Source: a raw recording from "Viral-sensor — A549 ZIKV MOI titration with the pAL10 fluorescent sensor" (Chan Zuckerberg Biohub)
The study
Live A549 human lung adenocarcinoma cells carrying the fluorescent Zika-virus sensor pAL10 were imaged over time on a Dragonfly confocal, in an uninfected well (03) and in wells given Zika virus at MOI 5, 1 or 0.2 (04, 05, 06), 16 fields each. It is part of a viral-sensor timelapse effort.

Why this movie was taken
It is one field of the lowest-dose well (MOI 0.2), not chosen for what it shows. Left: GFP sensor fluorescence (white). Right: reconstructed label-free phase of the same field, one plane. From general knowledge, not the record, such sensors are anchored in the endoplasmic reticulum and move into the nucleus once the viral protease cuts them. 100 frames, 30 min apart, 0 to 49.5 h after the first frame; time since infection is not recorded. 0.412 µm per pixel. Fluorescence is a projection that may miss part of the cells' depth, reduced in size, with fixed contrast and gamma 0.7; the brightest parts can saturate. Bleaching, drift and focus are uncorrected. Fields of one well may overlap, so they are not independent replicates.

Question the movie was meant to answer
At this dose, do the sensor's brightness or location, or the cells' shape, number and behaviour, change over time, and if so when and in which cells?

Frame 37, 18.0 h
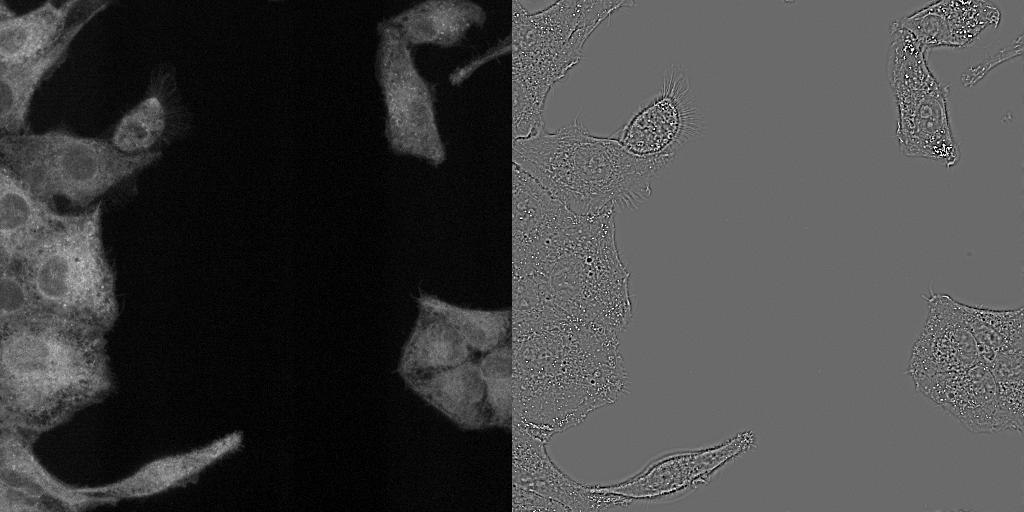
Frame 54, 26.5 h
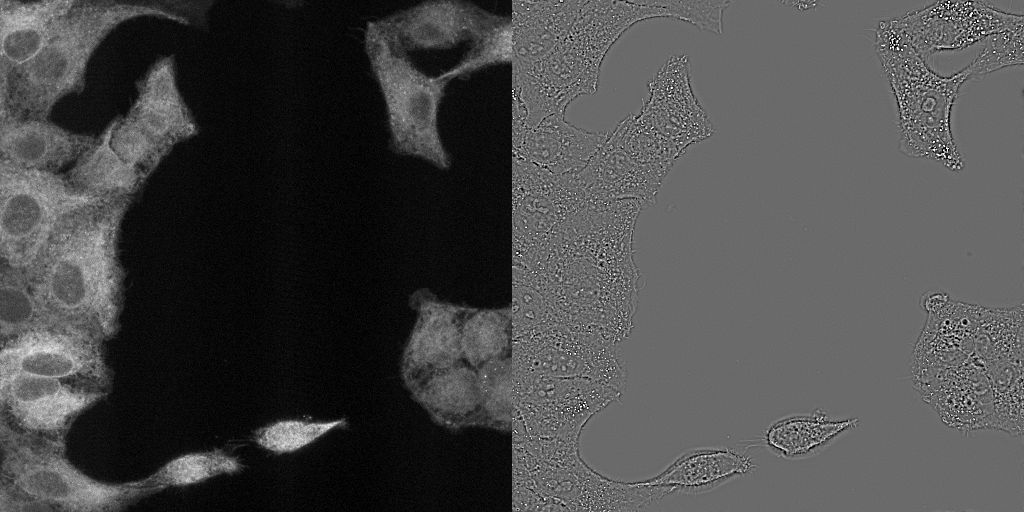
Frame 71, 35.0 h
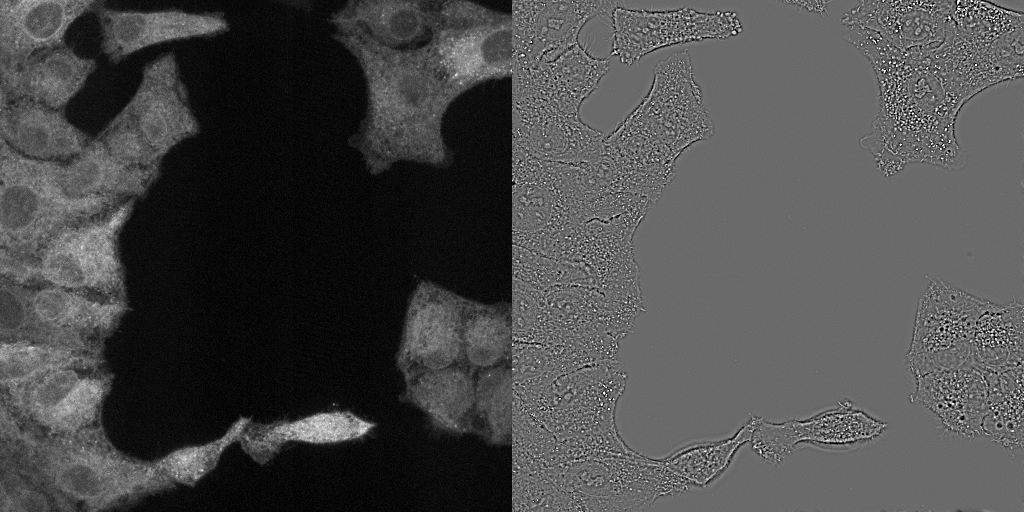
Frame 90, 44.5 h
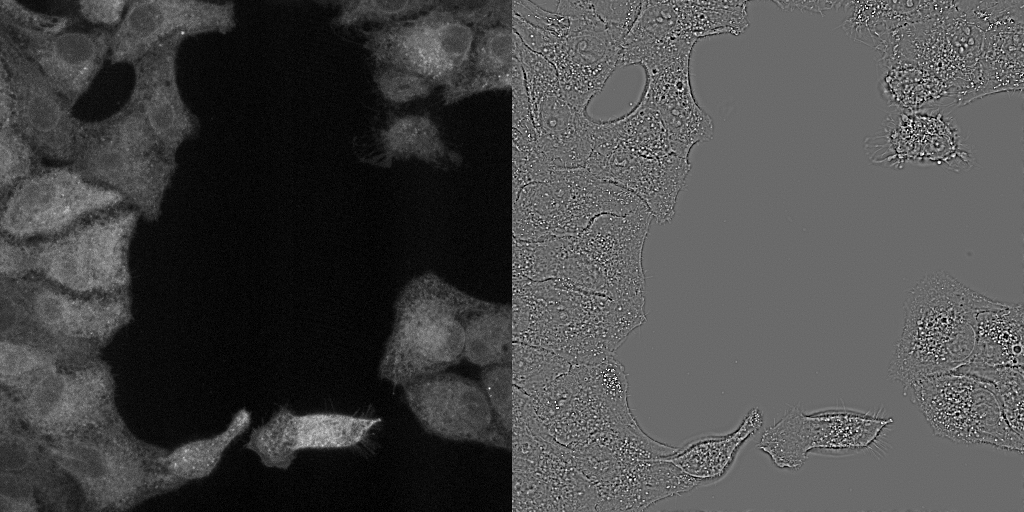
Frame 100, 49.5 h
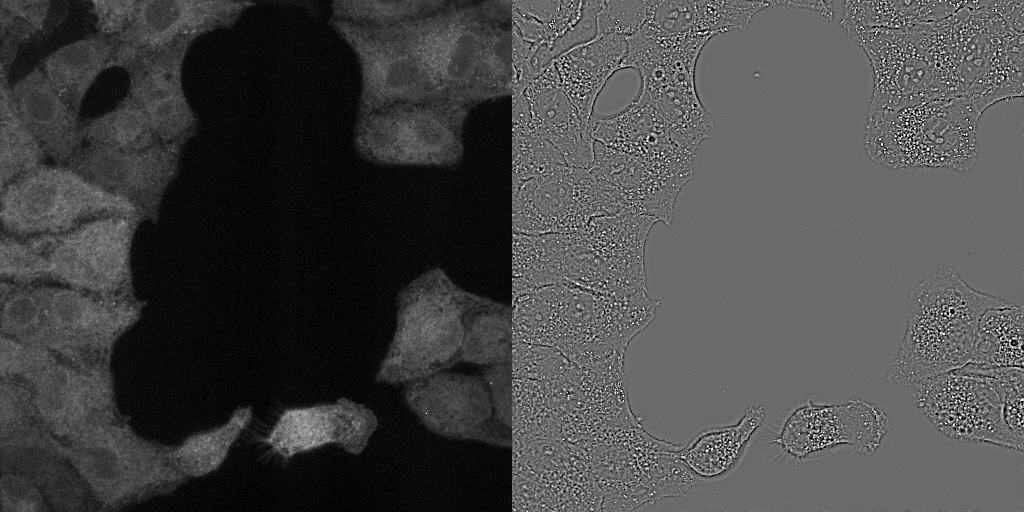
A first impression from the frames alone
Spindle cell reverses polarity for over 25 h and settles near a 2 h period. The frames and notes show a lamella facing the sister, withdrawing, appearing at the opposite end and returning. Cycles are about 1.4 h before 36 h, then about 2 h, with contacts at 43, 45, 47 and 49 h. The kymograph shows the body staying in one lane for about a day, with repeated bright and narrow phases and little net travel. Contact inhibition could explain each turn away, but the turns back begin with no visible contact. That suggests a self-sustained two-front oscillator, possibly Rac-Rho competition, that repeated contact has entrained. The tethered sister barely moves, so the pair is a natural comparison. The mechanism is inference, and 30 min sampling may alias the early period.

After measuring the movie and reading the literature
One cell paces between two neighbours for a day
One lung cancer cell in a gap between its sister and another cell group swapped its front from end to end for about 26 hours, with 23 of 26 successive strong fronts on the opposite side, but whether an internal clock or its neighbours turned it was not tested.

What could not be tested comes first: whether contact resets the rhythm, whether it persists without the sister, and whether isolated uninfected cells do the same. The cause is therefore open, and the claim covers one cell.

After the mother divided at about 22 h, one sister stayed tethered to the left-hand sheet and the other came free in the gap between that sheet and an island on the right. The free sister paced. It was segmented in 54 of 54 frames. A lamella opens at one end, the body follows in the next half hour, the old end shrinks to retraction fibres, and a lamella opens opposite. Strong lamellae switched side in 23 of 26 successive cases, 19 of 19 from frame 65 to 96 but only 4 of 6 earlier. It travelled 513 µm for 15 µm net.

The clock is weak. Before about 32 h there is no resolvable period. Intervals are then 1.0-1.5 h and 2.0 h from about 42 h. The late stretch is regular but has 3.5 cycles, and no period test survives correction for the number run. The 2 h interval starts later than the first reader said.

At the left, contact was measured near 12 of 14 lamellae, before and after the interval changed, so entrainment is not shown. At the right, none of 13 lamellae touched the island, and 2 turned with 25-27 µm clear; yet 9 of the last 10 stopped 11-13 µm away, so a neighbour effect through unseen filopodia remains possible. Rac and Rho were not imaged.

The nearest opened paper, PMC7153896, describes pole-to-pole shuttling on printed lanes. Its formula gives 1.8-2.2 h for this corridor, but does not predict the rise in interval, and its 70 µm lanes showed no periodic motion. What is left as new is a corridor bounded by living neighbours, in one cell.

Could the display produce this? Frames do not repeat, saturation is negligible, and projection or gamma cannot move a front from end to end. But the projection may merge cell edges at different heights and so create apparent contact, may miss thin processes, and 30 min sampling leaves the true period partly open; the lamella-body order argues against a 40-45 min alias but not a 22-24 min one. Choosing this cell because it looked rhythmic also favours a rhythm.

No second example was seen in 5 other movies, which were surveyed by eye and offered no equal case. Nothing ties the behaviour to virus.

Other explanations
1. Neighbour-driven reversal: contact inhibition at the left, and avoidance at short range or through filopodia at the right. For: contact near 12 of 14 left lamellae (10 of 10 from frame 65); 9 of 10 late right lamellae stop 11-13 µm from the island; filopodia dimmer than the threshold were not measured. Against: 2 of 13 right lamellae (frames 50, 58) turned with about 25-27 µm clear, and 2 of 14 left lamellae (49, 56) had no contact within a frame. About 28%; it may also act together with the best explanation.
2. Self-sustained oscillator entrained by contact (the first reader's version). Phase reset cannot be tested, no period survives correction for multiple tests, and contact is present in both the 1.5 h and 2 h stretches. About 8%.
3. Sampling alias. A 40-45 min cycle would invert the lamella-body order, which was not seen in 3 of 3 windows (inference); a 22-24 min cycle would keep it and is not excluded, but needs very fast whole-cell shuttling. About 4%.
4. Zika infection effect. No bright nuclear sensor is evident in this cell, unlike several cells of the same well, but its infection status is unknown. Unsupported.

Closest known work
Nearest opened: PMC7153896 (passages). MDA-MB-231 cells on fibronectin microlanes move pole to pole quasi-periodically, depolarise at one end, repolarise to the other, about 100 min per reversal, period linear in lane length. Same: alternating fronts of one cell in a bounded corridor on an hour scale. Differs: printed lanes, other cell line, and no periodic motion on 70 µm lanes.
PMC5436877 (passages): model, from melanoma observations, of two lamellipodia oscillating out of phase through Rac-Rho and matrix feedback. Differs: post arrays, other cells, no neighbour contact.
PMC5161303 and PMC3773336 (search openings only): reversal on contact in 1D collisions; the openings describe no day-long repeated contact.
PMC10014943 (search opening only): Rac-Rho-paxillin migration model.
PMC4246331 (could not be opened).
Left as new: only that living neighbours on an unpatterned surface bound the corridor, in 1 A549 cell.

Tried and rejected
Parent cell before division (frames 1-44): the tip extends and retracts, best period 2.4-2.6 h, not significant within windows (p 0.27, 0.30; whole trace p 0.012) and different from the daughter's, so no inherited rhythm claimed. A column-based gap measure was dropped because filopodia and shared columns made contact too frequent; a 2D mask distance at three thresholds replaced it and still overcalls. Top-right daughter pair (frames 2-17) stays joined with no comparable end-swapping by eye. The fixed-line kymograph mixes position, width and brightness and is weak evidence for a period. Microlane formula: matches the late period but not the rise. Searches for A549 oscillation and cells trapped between neighbours found no direct precedent.

